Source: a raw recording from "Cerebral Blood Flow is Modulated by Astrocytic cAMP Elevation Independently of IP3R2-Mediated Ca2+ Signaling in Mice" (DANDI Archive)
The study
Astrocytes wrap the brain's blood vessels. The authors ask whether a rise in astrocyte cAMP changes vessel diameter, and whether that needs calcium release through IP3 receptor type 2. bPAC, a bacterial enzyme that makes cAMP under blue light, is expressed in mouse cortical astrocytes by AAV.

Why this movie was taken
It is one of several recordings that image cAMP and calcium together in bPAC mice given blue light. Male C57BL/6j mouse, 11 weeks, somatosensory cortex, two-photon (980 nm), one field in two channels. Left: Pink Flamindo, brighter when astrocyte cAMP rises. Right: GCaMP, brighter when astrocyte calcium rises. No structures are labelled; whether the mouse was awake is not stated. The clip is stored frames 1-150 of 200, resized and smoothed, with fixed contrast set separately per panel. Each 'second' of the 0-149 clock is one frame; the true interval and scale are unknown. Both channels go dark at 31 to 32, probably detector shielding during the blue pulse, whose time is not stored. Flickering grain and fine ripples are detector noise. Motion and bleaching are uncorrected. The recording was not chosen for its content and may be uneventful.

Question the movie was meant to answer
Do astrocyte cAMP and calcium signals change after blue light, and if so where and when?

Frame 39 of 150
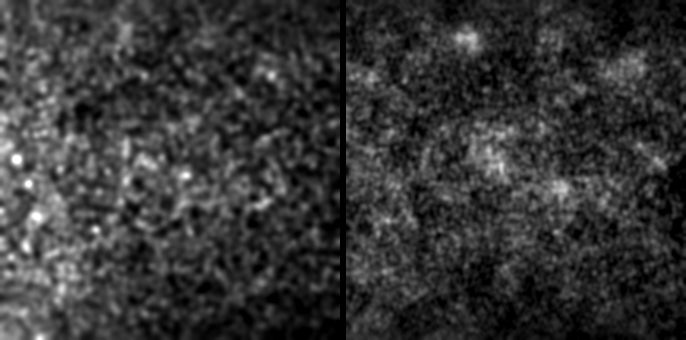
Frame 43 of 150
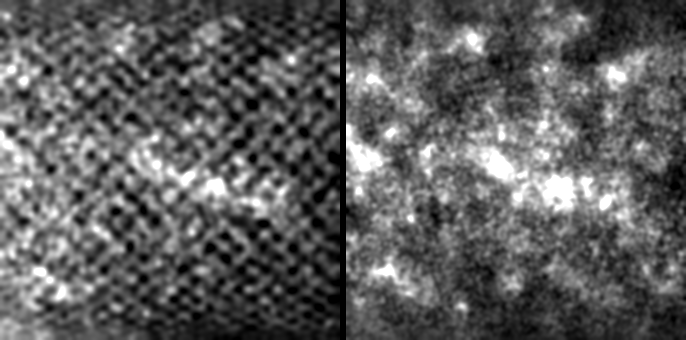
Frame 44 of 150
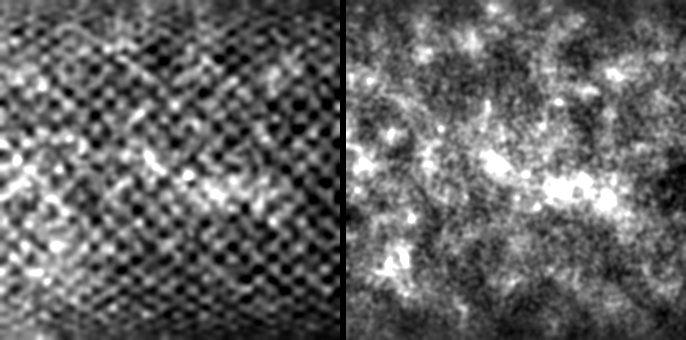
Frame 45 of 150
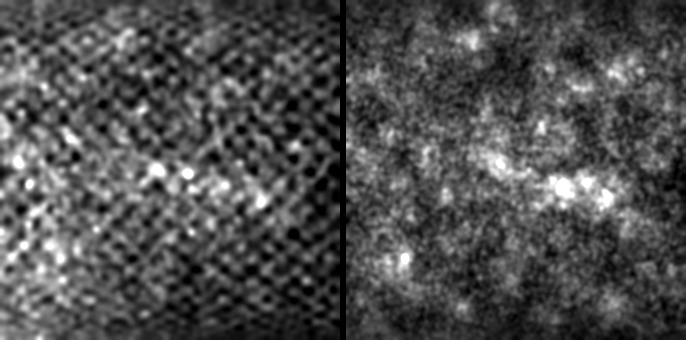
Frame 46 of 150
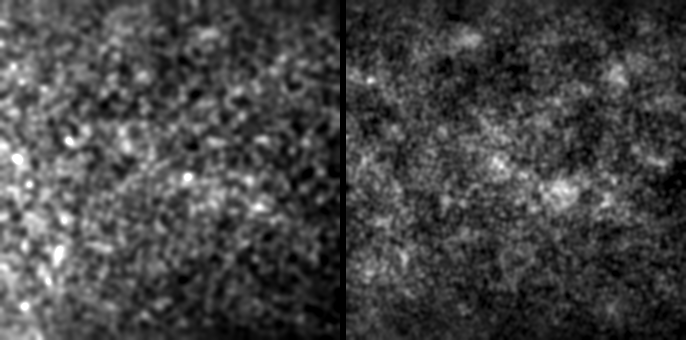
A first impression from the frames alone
Astrocyte calcium is already high across the field in the first visible frame after the two-frame gap, while the earlier one-frame gap evokes nothing. GCaMP is at rest at frame 40, about doubled in mean at 43, peaks at 44 and is at rest by about 48. The single dark frame at 32 produced no change, so detector reopening alone does not explain it. The two dark frames are probably the blue pulse (inference). bPAC has to build up cAMP before PKA or Epac can act, so a calcium rise that is complete or nearly so at the first visible frame, with no resolved cAMP lead, raises two options. Either cAMP-to-calcium coupling is faster than one frame, or light acts by another route such as startle with noradrenaline, heating, or a direct effect on the sensor. The unknown frame interval is the main limit.

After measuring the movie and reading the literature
Astrocyte calcium surges right after a blue-light gap
In five of five recordings from three mice whose astrocytes make cAMP under blue light, astrocyte calcium rose across the field after the presumed light pulse, but without a light-only control the cause, cAMP or a reaction to the light, is untested.

What cannot be tested comes first: no bPAC-free recording, pulse time or frame clock is available, so the cause of the surge stays open.

The observation holds. In the main recording astrocyte calcium is at rest in frame 40, the detectors are dark for 41-42, and in frame 43 the field is bright. The mean display level goes from 47 to 98, peaks at 107 in frame 44 and is 49 by frame 48, about 49-58 baseline SD. It is patterned, without large image shifts. The one-frame gap at 32 evokes nothing; that controls for the shutter, not for light. Averaging, smoothing and clipping can blur or trim the rise but not create it.

A surge follows the two-frame gap in 5 of 5 movies from three mice. Calcium is already raised at the first visible frame in 4 of 5. In 16130341 it is at baseline on reopening and peaks six frames later. The mean is still rising after reopening in all five, so 'complete at the first visible frame' is too strong.

'No resolved cAMP lead' does not speak against cAMP. Partly dark frames in two movies keep about a fifth of normal contrast, suggesting that a stored frame averages four or five scans (inference), so two dark frames may be long enough for bPAC to act. The cAMP channel jumps too, but much of this may be calcium bleed-through, and what is left at frame 43 changes sign with the correction factor. The order of the two signals is unreadable. Later, with calcium near rest, the cAMP channel stays raised in 4 of 5 movies whatever the factor. In the main movie and 16130352 this offset hardly follows the resting sensor pattern (r 0.16, 0.03), so a background offset is not excluded, and 16130341 lacks it.

I prefer bPAC-made cAMP as the cause, at 55%. Gs-driven cAMP raises calcium in cultured astrocytes through PLC and released ATP (PMC4169180), and brief startle gave no significant cAMP rise (PMC6981284). Startle to visible light is the main rival, 32%: smaller spontaneous events have related maps and similar decay, and opsin-free awake mice in the same laboratory responded to cortical light with vessel dilation (PMC10487464). A direct sensor effect is unlikely, given the continued rise and the late peak.

The source paper did not come up in searches. Its title names IP3R2-mediated calcium signalling, so a light-evoked calcium rise is probably shown there; I could not check. Against PMC4169180, only the in vivo, possibly receptor-free setting is left as new.

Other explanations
(1) Arousal or startle to visible light through noradrenaline and alpha1 receptors, about 32%, alone or with bPAC. For: field-wide and brief; smaller spontaneous events in 3 of 5 movies have related maps (4 of 4 event comparisons, r 0.32-0.52, null about 0) and similar half-decay (spontaneous 0.95-2.0 frames, evoked 0.9-2.3); delayed surge in 16130341; awake opsin-free mice in the same laboratory had vessel dilation to cortical LED, ascribed to seeing it (PMC10487464). Against: no image movement at the pulse in 5 of 5, though stillness does not exclude arousal; wakefulness is not recorded; brief noradrenaline gives little cAMP. Related maps may only show where GCaMP is expressed (evoked map against resting GCaMP r 0.47-0.53).
(2) Direct light effect on the sensors or afterglow, about 5% for the calcium surge. Against: mean still rising after reopening in 5 of 5; 6-frame lag in one; pattern changes. It remains open for the small late offset in the cAMP channel. Blue light alone caused little Pink Flamindo change in HeLa cells (PMC5544736).
(3) Heating or opsin-free light-driven calcium, about 7%. One wild-type slice control showed no calcium change to 40 s blue light (PMC12440239).
(4) Shutter or detector artefact, about 1%: nothing after frame 32, and the surge is spatially structured.

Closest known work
Nearest opened: PMC4169180. In cultured astrocytes light on opto-beta2AR (Gs) raises calcium, blocked by adenylate cyclase and PLC inhibitors and largely by apyrase or P2Y1 block. Same: optical cAMP route to calcium. Differs: receptor, not bPAC; culture, not cortex. Left as new: only the in vivo setting and, if cAMP is the cause, a receptor-free trigger; both are probably in the unread source paper.
PMC6981284 (opened): GCaMP and Pink Flamindo in mouse cortical astrocytes; startle or brief noradrenaline release raises calcium fast, cAMP slowly or not at all. No bPAC.
PMC10487464 (opened): same laboratory; 1 s blue light with PMTs shuttered, Opto-alpha1AR calcium; opsin-free awake mice had a vascular response to the LED. Gq, not cAMP.
PMC5544736 (opened): bPAC with Pink Flamindo in HeLa; rapid rise, little from light alone.
PMC12440239 (opened): ChR2 astrocytes; wild-type slice shows no blue-light calcium change (1 mouse).
PMC12554215 (opened): DdPAC in cortical astrocytes, plasticity and blood flow; no matching calcium timing in the passages read.
PMC8019746 (opened): Opto-alpha1AR mice; Gq, not cAMP.
PMC13355343 (not opened; abstract only): noradrenergic calcium/cAMP crosstalk in olfactory bulb astrocytes.

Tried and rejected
Early cAMP step at the first visible frame: withdrawn, because its sign depends on the bleed-through factor in 3 of 5 movies (main, 16130347, and zero at 0.25 in 16130352). Spontaneous events, meant to fix that factor, gave weak slopes (0.03-0.11, r 0.06-0.28). Partial shutter opening as cause of a low first frame: no dark columns on reopening and no left-channel loss. Motion at the pulse: none; one outlier at frame 88 of 16130351. Frame interval from gap length: failed, because pulse length is not stored and acquisition may pause. Display and processing: resizing and 2-3 px smoothing are the same in every frame and fixed contrast cannot create a step; clipping trims the peak; scan averaging can hide a rise and blur its onset; the 150-of-200 excerpt starts 40 frames before the pulse, so it cannot have produced the surge.

